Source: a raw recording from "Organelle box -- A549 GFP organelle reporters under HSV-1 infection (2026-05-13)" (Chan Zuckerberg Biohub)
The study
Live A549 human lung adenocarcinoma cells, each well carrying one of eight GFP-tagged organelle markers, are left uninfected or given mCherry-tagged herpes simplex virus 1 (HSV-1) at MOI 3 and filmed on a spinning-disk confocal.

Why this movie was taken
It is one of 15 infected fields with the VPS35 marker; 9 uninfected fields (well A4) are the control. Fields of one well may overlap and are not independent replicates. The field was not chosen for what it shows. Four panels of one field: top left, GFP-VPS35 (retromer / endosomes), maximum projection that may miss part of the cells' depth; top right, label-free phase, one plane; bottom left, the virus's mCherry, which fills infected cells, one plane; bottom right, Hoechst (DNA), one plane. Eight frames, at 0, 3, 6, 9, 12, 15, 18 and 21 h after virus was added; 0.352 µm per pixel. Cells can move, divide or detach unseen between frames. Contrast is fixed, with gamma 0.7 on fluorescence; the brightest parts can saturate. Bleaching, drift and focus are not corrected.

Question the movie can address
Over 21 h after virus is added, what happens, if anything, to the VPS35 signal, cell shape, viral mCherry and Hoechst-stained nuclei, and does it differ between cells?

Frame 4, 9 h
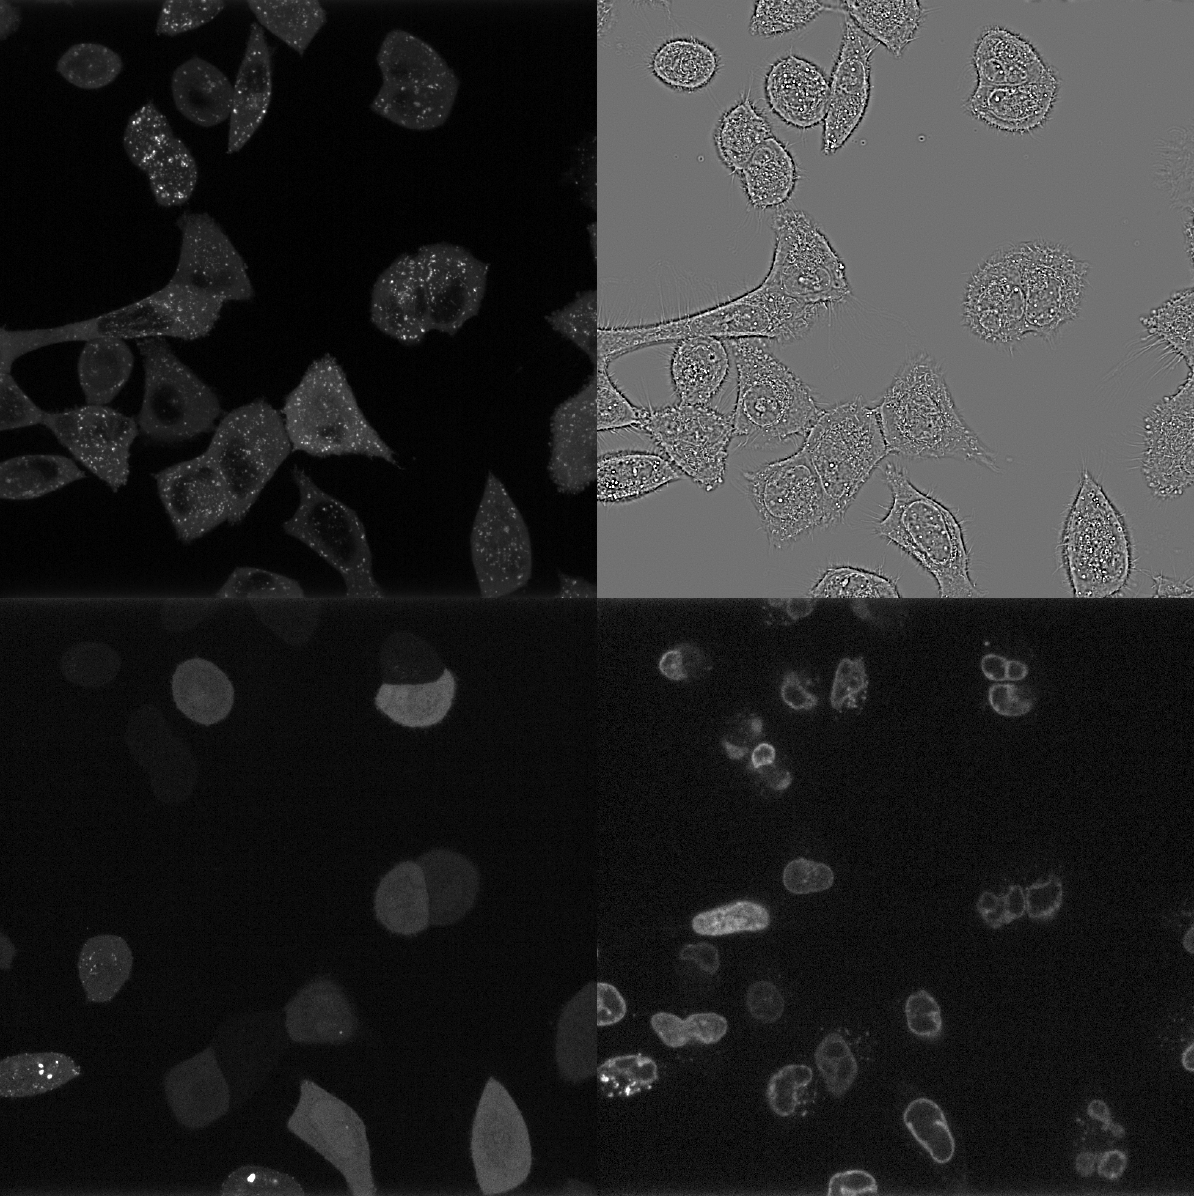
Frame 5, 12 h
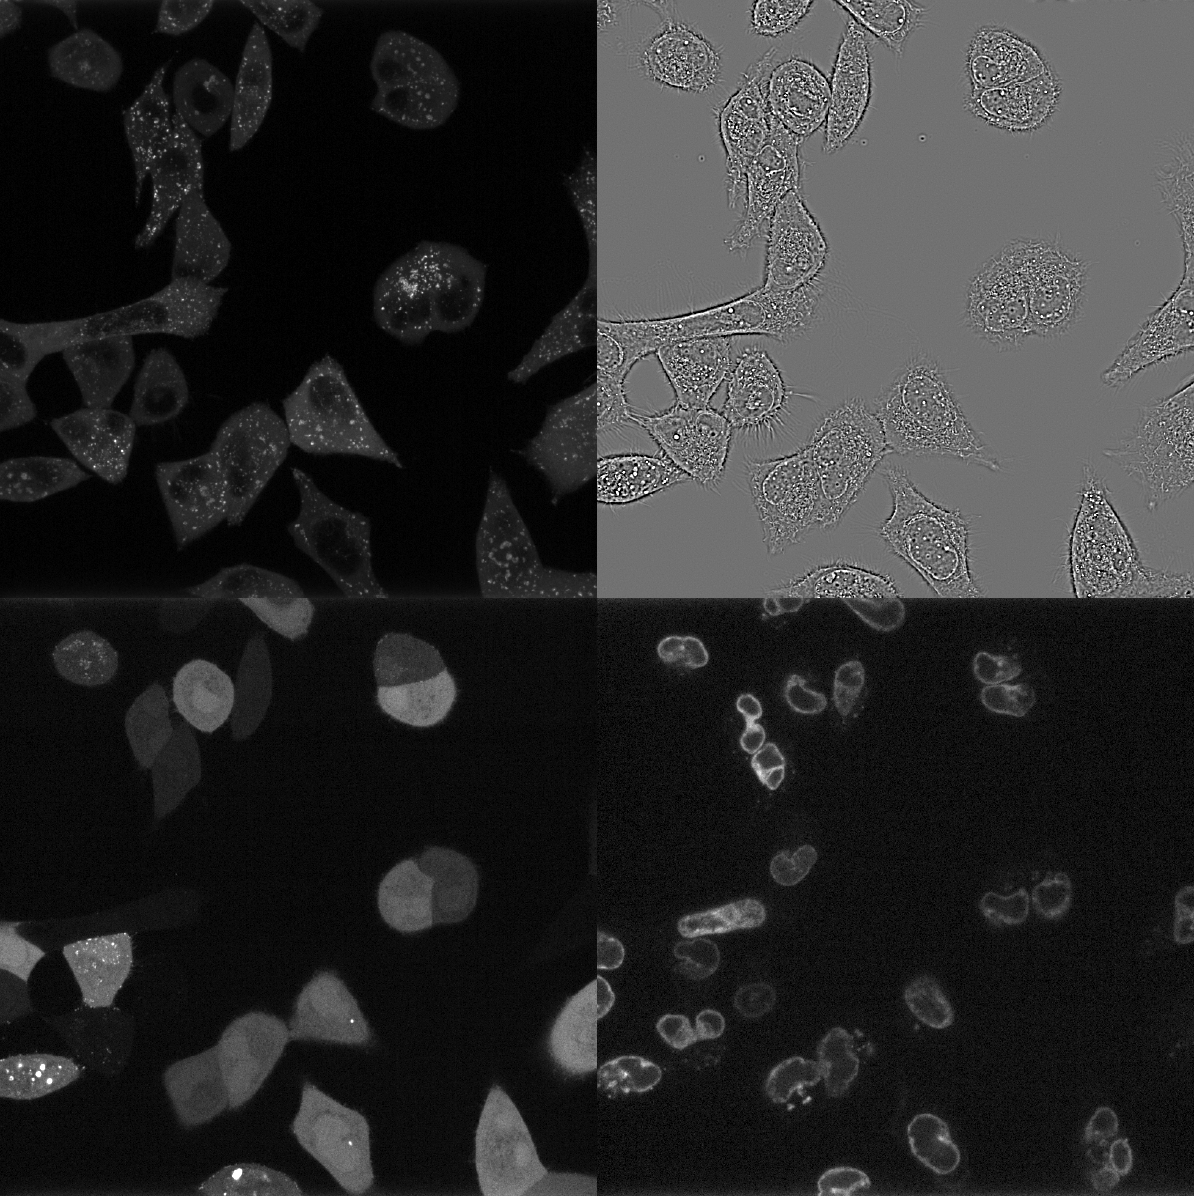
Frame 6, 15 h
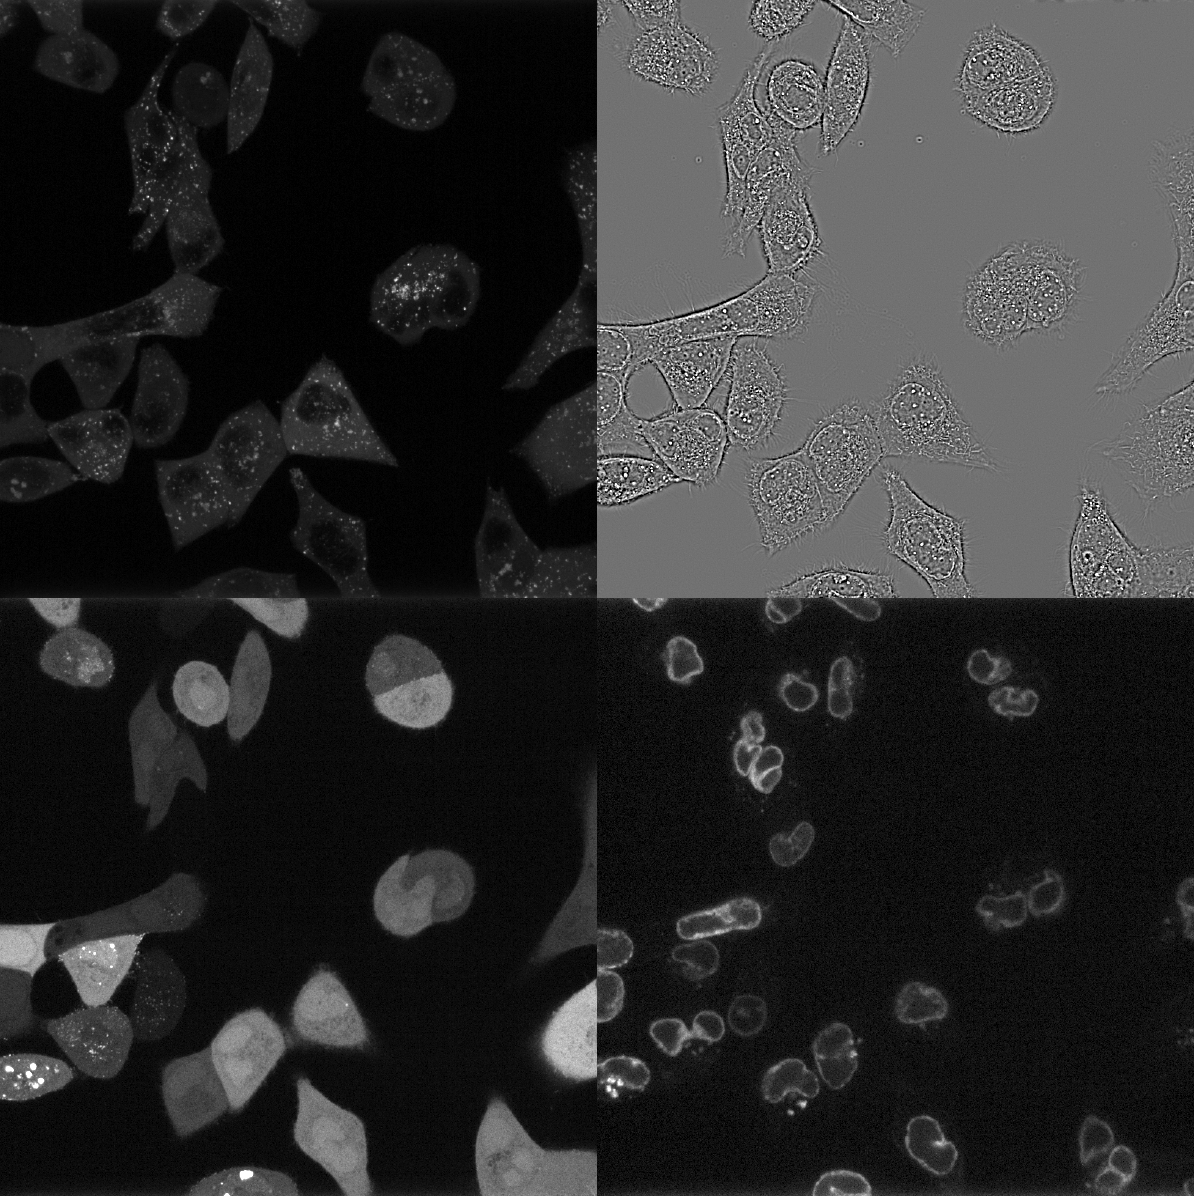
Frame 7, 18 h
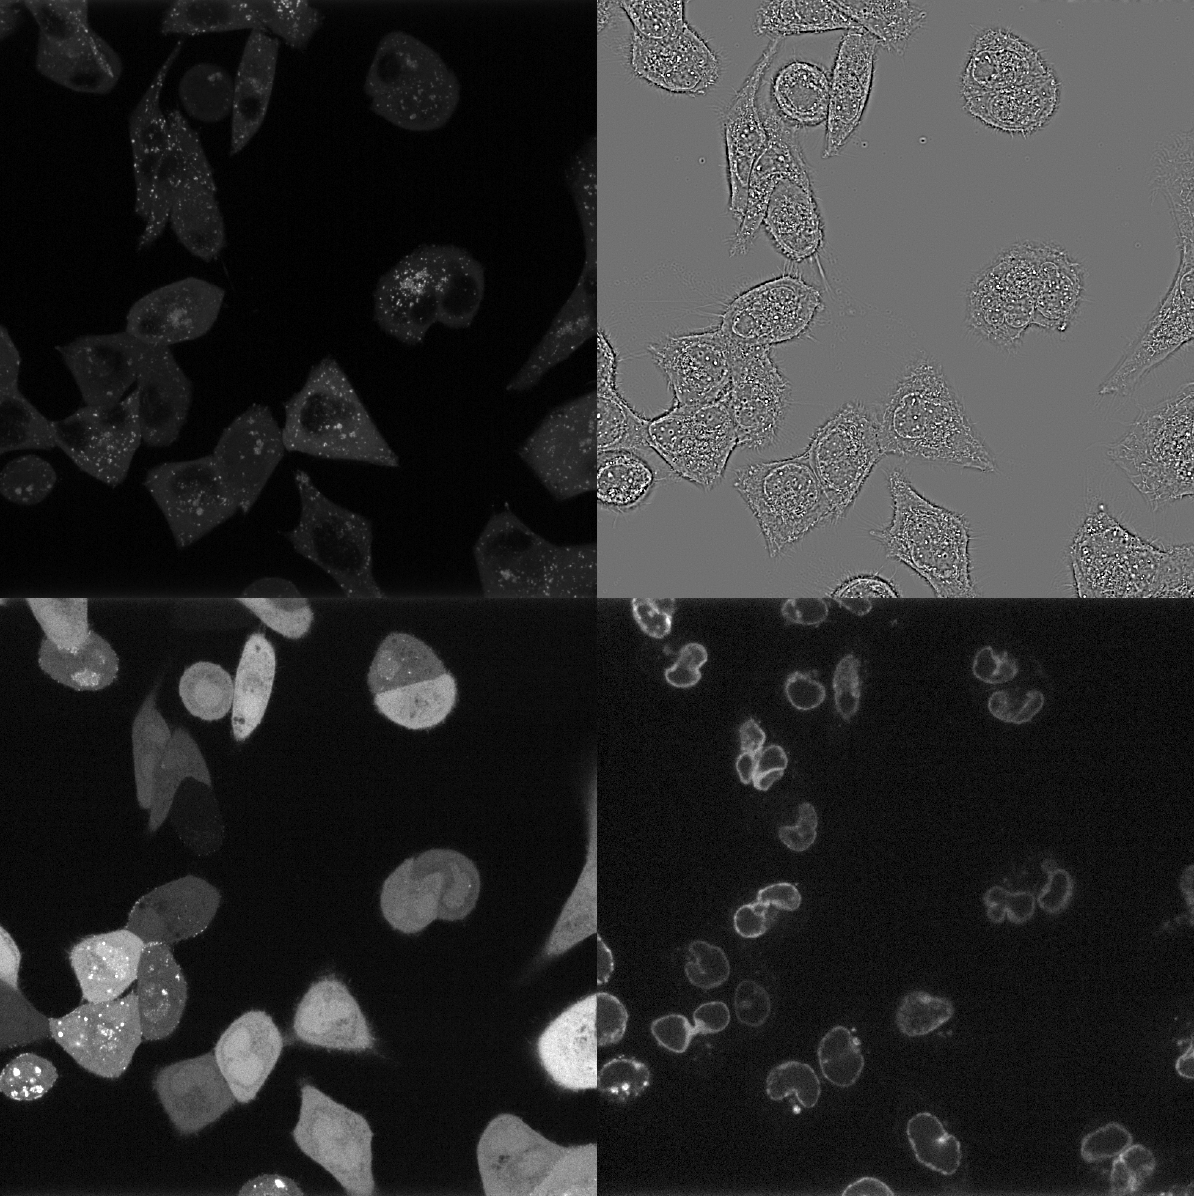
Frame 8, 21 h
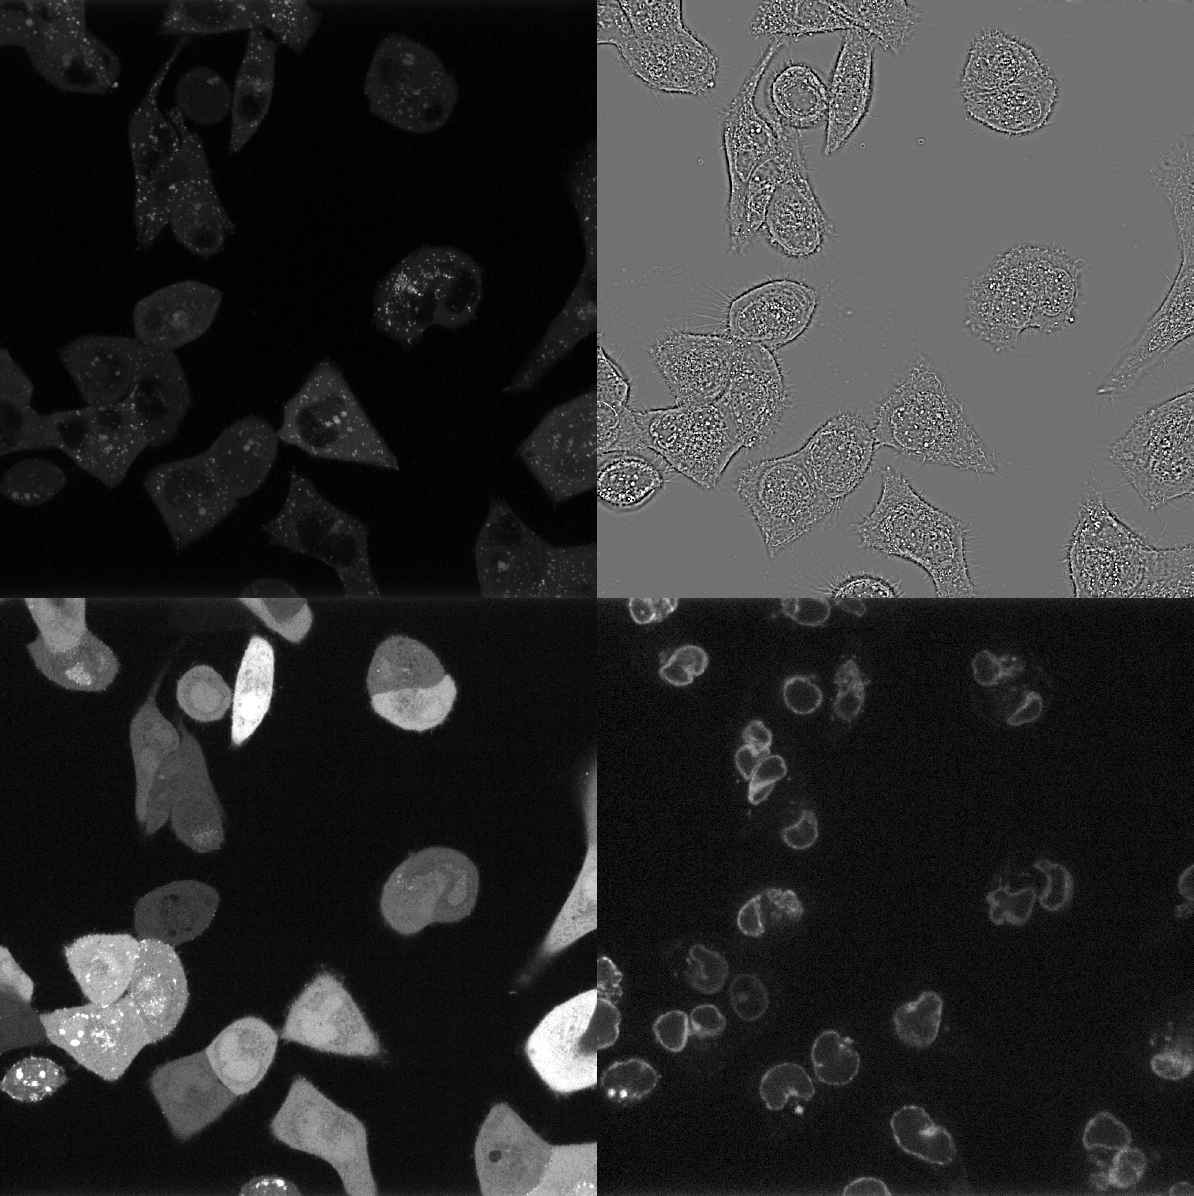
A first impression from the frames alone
Chromatin moves to the nuclear rim hours before viral mCherry is detectable. Seen: the lowest upper-island cell has a Hoechst rim by 12 h, stays mCherry-dark through 15 h, is barely detectable at 18 h and approaches its neighbour's level at 21 h. Several cells that first became positive at 9 h already had rims at 6 h. Known: growing HSV-1 replication compartments push host chromatin outward, and such rims are rare in the uninfected fields. Inference: replication may run for six hours or more before reporter accumulates in some cells, so reporter onset would misdate infection. A rim from infection-induced nuclear stress without replication, or a late secondary infection, is also possible.

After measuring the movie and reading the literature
DNA rim does not precede virus signal by hours
In cells infected with a red-tagged herpes virus, DNA usually moves to the edge of the nucleus when the red signal appears or a few hours later; none of the cells we could test did so six or more hours earlier, as had been suspected.

Tests that would settle cause (ICP4/ICP8 staining, a polymerase inhibitor, finer sampling) cannot be run on these data. What can be tested, the order of rim and mCherry, came out against the claim.

HSV-1 replicates in nuclear compartments that grow and push host chromatin outward, so a Hoechst-filled nucleus becomes a hollow ring. The first reader proposed that in some cells the ring appears six hours or more before viral mCherry.

The key cell does not show this. Its late mCherry is real: background through 15 h, weak at 18 h, strong at 21 h. But from 6 to 15 h its edge-to-core Hoechst is 1.22-1.39, the 51st-80th percentile of focus-matched uninfected nuclei, whichever of five mask thresholds is used (1.07-1.39). The interior empties by 21 h (2.18). mCherry comes first.

The population agrees. In four infected fields, 0 of 32 nucleus-frames lying six hours or more before their own mCherry onset exceed an index of 1.6. From 6 h on, 3 of 124 dark nuclei exceed 1.9, against 2 of 182 uninfected (p=0.40) and 170 of 329 mCherry-positive. Of 58 tracks at threshold 1.6, the rim led in 3, coincided in 23, followed in 17 and never crossed in 15; every lead was one frame. Sham onsets on uninfected tracks predict 4.2 such leads by chance.

Evidence the other way: at the stricter threshold 1.9, two tracks lead where sham onsets predict 0.1. Both nuclei look hollow one frame before mCherry, but both values depend on the mask (1.50-1.65 and 1.27-2.06). A rare lead of one frame or less is therefore open, and the 3 h sampling could hide short leads among the 23 coincident tracks.

Why the impression arose is inference. Healthy in-focus A549 nuclei have a thin bright outline, Hoechst was blurred at 0 h in all fields and sharpened later, and faint mCherry looks black on the fixed display: counting weakly positive nuclei as dark raises dark-rimmed nuclei from 3/97 to 8/124. Hoechst is a single plane, so focal depth alone can change an outline.

The remainder is known. Live Hoechst imaging with EYFP-ICP4 showed marginalisation from about 4 h in Vero, concurrent with compartment growth (PMC6832731); mCherry HSV-1 onset varies by more than 3 h between cells (PMC5671993). The dataset has no paper. All infected fields come from one well, so this speaks for these fields only. Whether the late cell was secondarily infected or slow cannot be told.

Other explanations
1. Six hours or more of rim before reporter (the reader's claim): about 3%. Against: 0 of 32 nucleus-frames, 0 of 58 tracks, and the named cell shows no rim outside the control range while dark. For: nothing measured; only 25 tracks had onset late enough to show it.
2. A real lead of one frame or less in rare cells: about 25%, compatible with the best explanation. For: main (107,346) at 6 h, index 1.93, mCherry 0.06; other3 (158,64) at 9 h, index 2.08, mCherry 1.1; both positive next frame; sham expectation at 1.9 is 0.1 of 58. Against: both are mask-sensitive (1.50-1.65 and 1.27-2.06); 3/124 dark vs 2/182 uninfected, p=0.40. The third dark nucleus (other2, 425 px) is a small body absent next frame. Another candidate, other2 (299,132), read 1.79 at 9 h automatically, 1.56 by a looser hand mask and 1.06 at 12 h, still dark.
3. Nuclear stress without replication: not needed, since dark nuclei match controls; untestable without ICP4/ICP8 staining.
4. Late secondary infection of the named cell: about 50%, inference. It touches positive cells and turns on between 15 and 18 h; slow primary infection looks the same.

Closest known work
Nearest: PMC6832731 (opened, passages). Live Hoechst-stained Vero cells with EYFP-ICP4 HSV-1, MOI 5: ICP4 foci at 2 h, compartments merge and chromatin moves to the rim from about 4 h; later in B cells. Same: marginalisation over time, after an early viral protein is visible. Differs: A549, cell-filling mCherry, 3 h sampling. Nothing of substance is left as new; only rim timing against this particular reporter.
PMC5671993 (opened, passages): mCherry HSV-1 under a CMV promoter, Hoechst-tracked Vero cells, onset varies by more than 3 h at MOI 5. Same: asynchronous onset. Differs: the passages read do not relate onset to chromatin shape.
PMC7948757 (opened, passages): ICP0/gC reporter virus, mixed stages at each time point. Differs: staged by viral proteins.
PMC5378911, PMC5473834, PMC8673650 (not opened, abstracts): marginalised chromatin and capsid egress. PMC10901367 (not opened): heterogeneous single-cell kinetics.

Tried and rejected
Tests the claim needs and that could not be run: ICP4/ICP8 staining, polymerase inhibitor, 15-30 min sampling, Hoechst z-stacks. Run: mCherry cuts 1.3-10 and rim cuts 1.55-1.9; focus matching; depth profiles; mask-threshold sweep and sham onsets.
Correction: hand masks in a check were looser than the automatic ones, not tighter; main (163,397) at 9 h read 1.15 (1406 px) vs 1.56 (649 px). The index falls with loose masks: even the named cell's clear 21 h rim drops to 1.18 with the loosest, so single values near 1.5 are unsafe, and group comparisons use one fixed segmentation.
Data form: single-plane Hoechst can make or hide a rim with focal depth; gamma and fixed contrast hide faint mCherry to the eye; the GFP projection was used only to find cell-free background. Values were linearised for Hoechst. Tracks are nearest-neighbour, checked by eye only for the named cell and rim candidates. Not opened: 11 infected and 7 uninfected fields.

